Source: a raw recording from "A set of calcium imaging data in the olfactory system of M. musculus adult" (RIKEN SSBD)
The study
In vivo two-photon GCaMP imaging at several levels of the olfactory system, comparing activity during nasal airflow (natural breathing, artificial sniffing or continuous flow) and during odors at several dilutions.

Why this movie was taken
It is one trial of a concentration series with valeraldehyde, benzaldehyde (1:2700 and 1:900 listed for each) and a no-odor blank, so trials can be compared across odor and dilution. This trial is valeraldehyde 1:900 (read from the file label). The mouse is living and tracheotomized, with artificial sniffing at one cycle per 0.6 s (inferred). GCaMP3 (brighter when calcium rises) reports mitral/tufted cells, probably their dendrites in glomeruli (inferred). Both panels show the same 509 x 24 µm strip, 0.66 µm per displayed pixel. Top: gray fluorescence, fixed contrast, lightly smoothed. Bottom: dF/F against the 48-53 s mean, blurred by 4 µm; black no change, red +30%, yellow +80%, white +150% or more, blue -25%, cyan -50%. The 207 frames, 0.106 s apart, each average 3 scans and cover 48.0-69.8 s of a 73 s recording. Stimulus times were not recorded; odor onset near 55 s is inferred from signal timing in sampled trials; offset is not given. There is no motion, bleaching or detector-offset correction.

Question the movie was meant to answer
Does fluorescence change along the strip during the odor trial, and if so where, when and in which direction?

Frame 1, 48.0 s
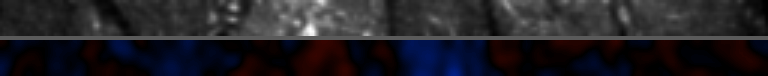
The strip probably crosses several glomeruli of the mouse olfactory bulb, where sensory neurons carrying the same odorant receptor converge and excite the dendritic tufts of mitral and tufted cells. GCaMP3 reports calcium in those cells, probably in the tufts, so each glomerulus can brighten or dim as a unit. In other work, excitatory input and depolarization raise this calcium, while periglomerular and other inhibitory interneurons can lower it. Because this mouse breathes through a tracheotomy, artificial sniffing sets nasal airflow, and airflow alone can drive some sensory neurons mechanically. The trial asks what valeraldehyde adds to, or subtracts from, that ongoing activity.

The cells are now in their pre-odor state, about 7 s before the inferred onset. Resting fluorescence fills patches roughly 60-120 µm wide, about glomerular size, separated by dark gaps that may be vessels or unlabelled tissue between glomeruli; one patch is brightest, reflecting more indicator, more resting calcium or better focus. Activity is not flat: the patch beside the brightest one sits as a block below its baseline mean, while parts of the brightest one are slightly above. Such a compartment-wide dip could be one phase of a sniff-driven rhythm, but a single frame cannot separate that from slower drift, noise or tissue movement.

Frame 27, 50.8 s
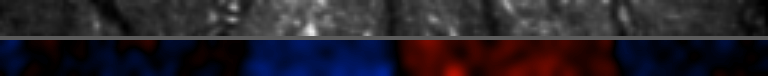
Before odor, neighbouring glomeruli keep cycling, each as a unit but out of step with one another. Calcium in the brightest glomerulus completes one swing about every 0.6 s: it is 8-10% below its mean at 48.5, 49.1, 49.7 and 50.3 s, 10-14% above it in between, and falling again at 50.8 s. The glomerulus two patches along does nearly the opposite, dipping at 49.4 s when the brightest one is high, and the one between them rises at 49.0, 50.1 and 50.8 s. The flanking tissue follows the brightest one by only about 3%.

These swings fit the inferred 0.6 s sniff cycle: 48.0 and 49.8 s, three cycles apart, look alike. This supports reading the earlier dip as one phase of a rhythm. Airflow probably drives sensory input to each glomerulus with its own delay, and local inhibition may shape the troughs. Stable landmarks and opposite signs meeting at glomerular borders make tissue movement a less likely cause, though it is not excluded. The current map is therefore a sniff phase, not a lasting activation.

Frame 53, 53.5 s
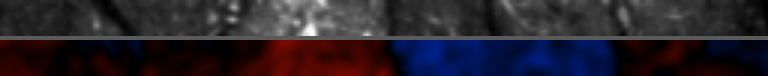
The three glomeruli are still cycling with the artificial sniff, and there is no odor response yet. Frames a multiple of 0.6 s apart match. At 51.7 and 53.5 s the brightest glomerulus is above its mean while its neighbour and the next one along are below. At 50.8 and 52.6 s this reverses, more weakly in the neighbour the second time.

Arranged by phase of the inferred cycle, the neighbour probably leads the far glomerulus by about 0.1 s. It is already slightly up at 53.1 s, when the far one is mostly low, and already down at 52.1 s, when the far one is still near or slightly above its mean. The brightest glomerulus peaks roughly half a cycle later. Different airflow sensitivities or sensory delays could set this order.

The baseline averages over these cycles, so a trough need not mean inhibition, as the earlier note suggested; calcium decaying between sniffs would suffice. An odor effect must therefore outlast or exceed this rhythm.

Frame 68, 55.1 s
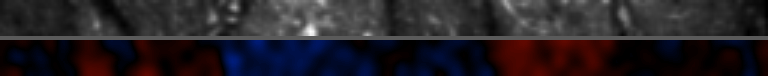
The three glomeruli are still locked to the artificial sniff up to the inferred odor onset, so airflow, not valeraldehyde, probably still sets most of their calcium. The brightest one is high at 53.5, 54.0 and 54.8 s and low at 53.7, 54.3, 54.6 and 55.1 s, as a 0.6 s cycle predicts. The far one does nearly the reverse. Cycle after cycle, the peaks do not build.

The neighbour's lead over the far glomerulus holds: at 54.8 s it has returned to near its mean while the far one is still low, and at 55.1 s it is slightly low while the far one is high. The two probably receive the same airflow through sensory neurons with different delays.

One possible departure is the tissue flanking the brightest glomerulus on the side away from its neighbour. It is weakly and patchily raised at 55.1 s but low at 54.6 s, a nearby sniff phase. This could be the first odor-driven input, or noise; only persistence over further sniffs would tell.

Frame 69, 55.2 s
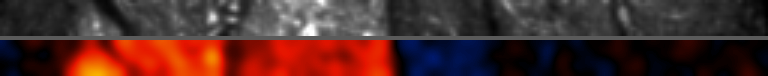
Valeraldehyde has probably now reached the sensory neurons, and the glomeruli they excite respond within one 0.1 s frame. The brightest glomerulus goes from about 5% below its mean to 25% above it, roughly twice its largest pre-odor peak. The flanking tissue on its other side rises further, to about 35%, with a spot near 65%. That tissue has a dark gap across it, so it may hold more than one glomerulus.

The weak rise there at 55.1 s now looks like the start of this response rather than noise. The brightest glomerulus was due to rise at this sniff phase, so the odor probably adds to the airflow-driven input, causing mitral/tufted calcium to climb steeply. In the blank trial of the same field this glomerulus falls instead from about 55.2 s, so switching the air stream alone does not explain the rise.

The activation stops sharply at the border with the neighbour, which is slightly below its mean, while the far glomerulus has fallen back to about its mean. Both fit their usual sniff phase, so neither yet shows odor inhibition. Landmarks stay in place, which argues against movement.

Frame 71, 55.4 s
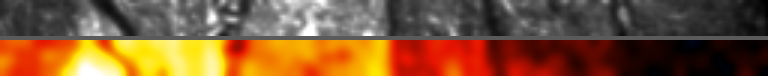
Valeraldehyde-driven excitation is now recruiting more glomeruli, probably as their sensory neurons fire at different delays after the odor arrives. The early responders keep gaining calcium: the flanking tissue reaches about 80-120%, with one spot at 150% or more, while the brightest glomerulus slows toward 60%. The tissue beyond the flank, at that end of the strip, barely changes until 55.3 s, then jumps to about 40-50% in one frame. Such a late, steep start is not what light scattered from its already bright neighbour would give. Lower receptor sensitivity or slower odor delivery could explain the delay.

The neighbour, still below its mean at 55.2 s, climbs to about 30%. A rise was due at this sniff phase, but this one exceeds its pre-odor swings. The far glomerulus is low at 55.3 s, then slightly raised at 55.4 s, when its rhythm predicts a trough, as at 54.8 s. Valeraldehyde may therefore be reaching both, the far one weakly; no glomerulus shows lasting suppression.

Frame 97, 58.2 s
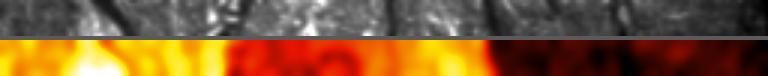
Valeraldehyde has now driven excitation along the whole strip, but only some glomeruli sustain it. The tissue beyond the far glomerulus, silent at 55.4 s, joins at about 35% by 55.7 s, and the opposite end, late to start, overtakes the flank and reaches 150% or more from 55.8 s. That size weakens the earlier low-sensitivity explanation for its delay.

The responses ride on the sniff cycle and fade at different rates. Averaged over a cycle, the brightest glomerulus falls from about 65% to 25% and the opposite end to about 75%, while the neighbour holds near 75%, swinging between about 55 and 95%. The flank stays strongly raised. The far glomerulus peaks near 60% at 55.6 and 56.2 s, then its peaks shrink to about 30% at 56.8 s and 15% at 58.0 s; the tissue beyond it is already under 10% by 56.9 s.

The neighbour now peaks about 0.15 s earlier in the sniff than before odor, whereas the far glomerulus keeps its timing. Stronger sensory drive could bring it to threshold sooner; odor-evoked phase advance is described for mitral cells in other work [PMC7378796]. Continued activity elsewhere suggests odor is still present, so receptor adaptation or local inhibition probably ends the brief responses.

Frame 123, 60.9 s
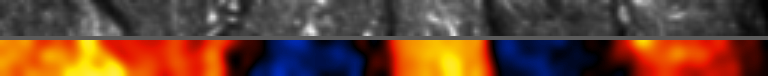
Valeraldehyde responses are now splitting: the neighbour stays excited, others fade, and the far glomerulus slips slightly below its pre-odor level. Comparing one sniff phase (58.2 and 60.0 s), the neighbour keeps about 70%, while the brightest glomerulus slips from about 30% to 20%. By 60.9 s the brightest averages only about 5% over a cycle, so each trough dips just below its mean, to -6% at 60.9 s. Its sniff rhythm never stopped: it still swings about 10% either way, but peaks roughly 0.1 s earlier than before odor. The opposite end also declines, from about 75% to 40% averaged over a cycle.

The far glomerulus differs. Its cycle average crosses its mean near 59 s and reaches about -8% by 60.9 s. Its troughs deepen only to about -12%, while its peaks, at 59.9 and 60.4 s, barely reach the mean. Local interneurons driven by active glomeruli could inhibit it, or its airflow-driven sensory input could have dropped.

The tissue beyond it climbs again from about 10% to 35-45%, with spots near 70%, and stays raised across phases. A weaker fade and recovery occurs in the 1:2700 trial. Its earlier fall was therefore not irreversible, which weakens simple receptor adaptation as the cause there; fading inhibition or late input could explain the rebound.

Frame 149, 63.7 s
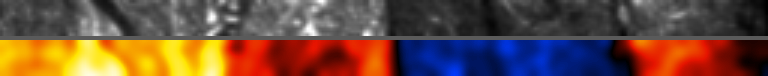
Valeraldehyde delivery has probably just ended, and the strip reorganizes rather than simply fading. The neighbour falls from about 60% at 61.4 s to under 5% at 61.8 s, then sits 13-16% below its mean from about 62.3 s with its sniff swing almost gone. The blank and 1:2700 trials also change abruptly at about 61.2-61.8 s, so a shared stimulus offset probably stops its odor input. Lost airflow-driven input or post-odor inhibition could take calcium below baseline; the dip recurs at 1:2700 and is not seen in the blank.

The brightest glomerulus switches the other way, from -12% at 61.6 s to about 35% at 62.3 s, and stays raised across phases. In the blank this glomerulus is held about 30% down from 55.5 s and rebounds from about 61.3 s, although the neighbour was not excited there. Loss of inhibition from the neighbour is therefore not needed; changed airflow or another inhibitory release could drive the rise.

The opposite end also climbs again, from about 40% to 75% averaged over a sniff, and the flank more modestly. Activity persisting after odor offset is reported in the mouse bulb [PMC13066794]; lingering odor is an alternative. The far glomerulus averages about 9% below its mean. Opposite changes meeting at a fixed border argue against focus drift.

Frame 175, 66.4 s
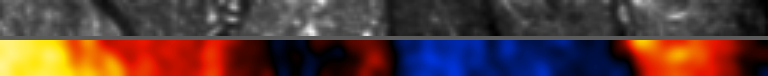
The sniff still paces these mitral/tufted cells while the late pattern settles: the brightest glomerulus quiets, the neighbour and far glomeruli stay suppressed, and both ends stay excited. At matched sniff phases the brightest one falls from about 25% to 11% (63.7 and 65.5 s) and from 21% to near baseline (64.6 and 66.4 s). Its reactivation was therefore brief. The same glomerulus also rises and then wanes after 61.3 s in the blank trial, so a rebound from the stimulus period, or waning input, fits better than an event specific to valeraldehyde.

The opposite end and the main flank now alternate. The end is near 100% at 64.6 and 66.4 s, when the flank is at its lowest, about 30-40%; at 65.5 s the end dips to about 60% and the flank rises to about 55%. Between them, a narrow wedge bordering the dark gap barely cycles and fades from about 100% to 55%, so this stretch probably holds a third glomerulus or overlapping ones. The end hardly cycled before odor, so sniff-locked drive here is new: residual odor arriving with each sniff, or airflow driving a still-excited circuit, could produce it.

The far glomerulus also cycles, from about -17% to -6%, so it still receives rhythmic drive despite its lowered calcium.

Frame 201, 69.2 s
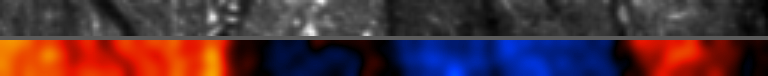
The circuit is nearing a steady after-state: the sniff still drives each glomerulus, but around a shifted calcium level. At matched sniff phases the opposite end changes little, from about 95% to 90% between 66.4 and 68.2 s and from about 55% to 45% between 67.4 and 69.2 s. Its present dimness is therefore mostly sniff phase. The flank still recovers slowly, the wedge next to the opposite end falling from about 45% to 30% averaged over a sniff.

The brightest glomerulus now swings about 10% either side of its mean, high at 67.8 and 68.4 s and low at 68.1 and 68.8 s, while the far one does the reverse, from about -20% to -5%. Their pre-odor opposition has largely returned, though the brightest still peaks slightly early in the sniff, so airflow-driven input probably paces them again.

The neighbour stays roughly 10-20% low with weaker swings. Reduced sensory input or persistent local inhibition could explain this; the far glomerulus's larger swings argue against complete input loss there. The flank and both ends stay raised, so recovery is incomplete; lingering odor or a slow after-response remains possible.

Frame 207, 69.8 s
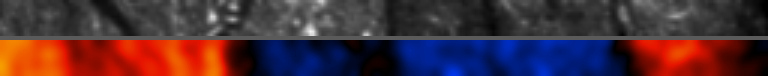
One last sniff cycle shows the after-state being actively renewed: each glomerulus receives a new pulse of drive at its own delay, then relaxes. The opposite end climbs from about 45% to 80% by 69.4-69.5 s and falls back, and the tissue beyond the far glomerulus peaks with it. The brightest glomerulus and the flank follow roughly 0.2 s later; the brightest goes from about -13% to 7% above its mean between 69.4 and 69.6 s. The far glomerulus again opposes it, closest to baseline at 69.3 s.

Re-excitation on every sniff means the raised calcium at the ends is not just slow indicator decay; residual odor or heightened responsiveness to airflow probably sustains it. The neighbour stays about 12-16% low, with only a small swing.

By 69.8 s the pattern nearly matches 69.2 s. Shifts in both directions thus outlast the response, glomerulus by glomerulus. In the blank trial the neighbour, far glomerulus and both ends finish within about 3% of baseline, which makes general slow drift unlikely. The neighbour's dip repeats at 1:2700, whereas the opposite end has returned to baseline there, so its lasting rise may need the stronger odor; these are single trials.

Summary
Sensory neurons excite mitral/tufted cells glomerulus by glomerulus, local interneurons can restrain them, and artificial sniffing paces this input. Before odor (48.0-55.1 s), the three central glomeruli (brightest, neighbour and far) swing about 6-11% either way with a 0.6 s period, the brightest opposing the far one, so airflow probably drives them. From about 55.2 s, valeraldehyde probably raises calcium well beyond this rhythm, first in the brightest glomerulus and its flank, then along the strip by 55.8 s, and makes the neighbour peak about 0.15 s earlier in each sniff. Responses soon diverge: the neighbour holds near 70% while the far glomerulus, after peaks near 60%, averages below its mean from about 59 s. At 61.4-61.8 s, probably odor offset, the neighbour loses its excitation and then falls below baseline, while the brightest briefly reactivates and the opposite end rises again. By 69.8 s sniff-paced cycling continues around shifted levels, with both ends raised and the neighbour and far glomerulus lowered.

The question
Yes for where, when and in which direction; only partly for whether odor causes every change. Fluorescence changes along the whole strip. The 55.1 and 55.2 s frames bracket the steep onset, and 55.4-55.8 s show its spread; the end beyond the flank reaches the display limit of 150%. At 58.2 s increases are largest in the flank, strong in the neighbour and that end, and weak past the neighbour. At 63.7 s the neighbour and far glomerulus are about 13% low between raised regions, and at 69.8 s the changes have not fully recovered. Sizes are hard to compare between dim and bright glomeruli, because the detector offset was not subtracted. The blank shows no large rise in the flank, end or neighbour at onset, and no late shift in the neighbour, far glomerulus or ends, so those changes probably depend on odor. It is not flat, however: the brightest glomerulus drops about 30% from 55.5 s and rebounds from 61.3 s, so part of its behavior may follow the air switch. Stimulus times are unrecorded and each condition was viewed once.

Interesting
1. Glomeruli a few tens of micrometres apart cycle in opposite phase before odor, and odor shifts some of them earlier in the sniff but not others. They may differ in sensory delay, airflow sensitivity or inhibition. The rhythm and shift are fairly certain, and the shift repeats at 1:2700; the cause is not. Record nasal pressure, vary the sniff rate, stop airflow, and image sensory-neuron terminals.

2. The neighbour drops from about 60% to near baseline within 0.5 s, then goes below it, as the brightest glomerulus rises. The drop and dip recur at 1:2700 and probably mark odor offset. The brightest also rebounds in the blank, without neighbour excitation, so inhibition between the two is not required. Log valve times and flow, vary odor duration, and silence periglomerular or short-axon cells.

3. Brief excitation in the far glomerulus gives way to mild lasting suppression, while tissue beyond it fades and then rebounds by 60.9 s. Both sequences recur, weaker in the excitation, at 1:2700. Delayed inhibition and its later release could shape both. I am fairly sure of the sequence, less of the mechanism. Repeat trials, and compare sensory-terminal calcium with mitral/tufted calcium while blocking GABA receptors locally.

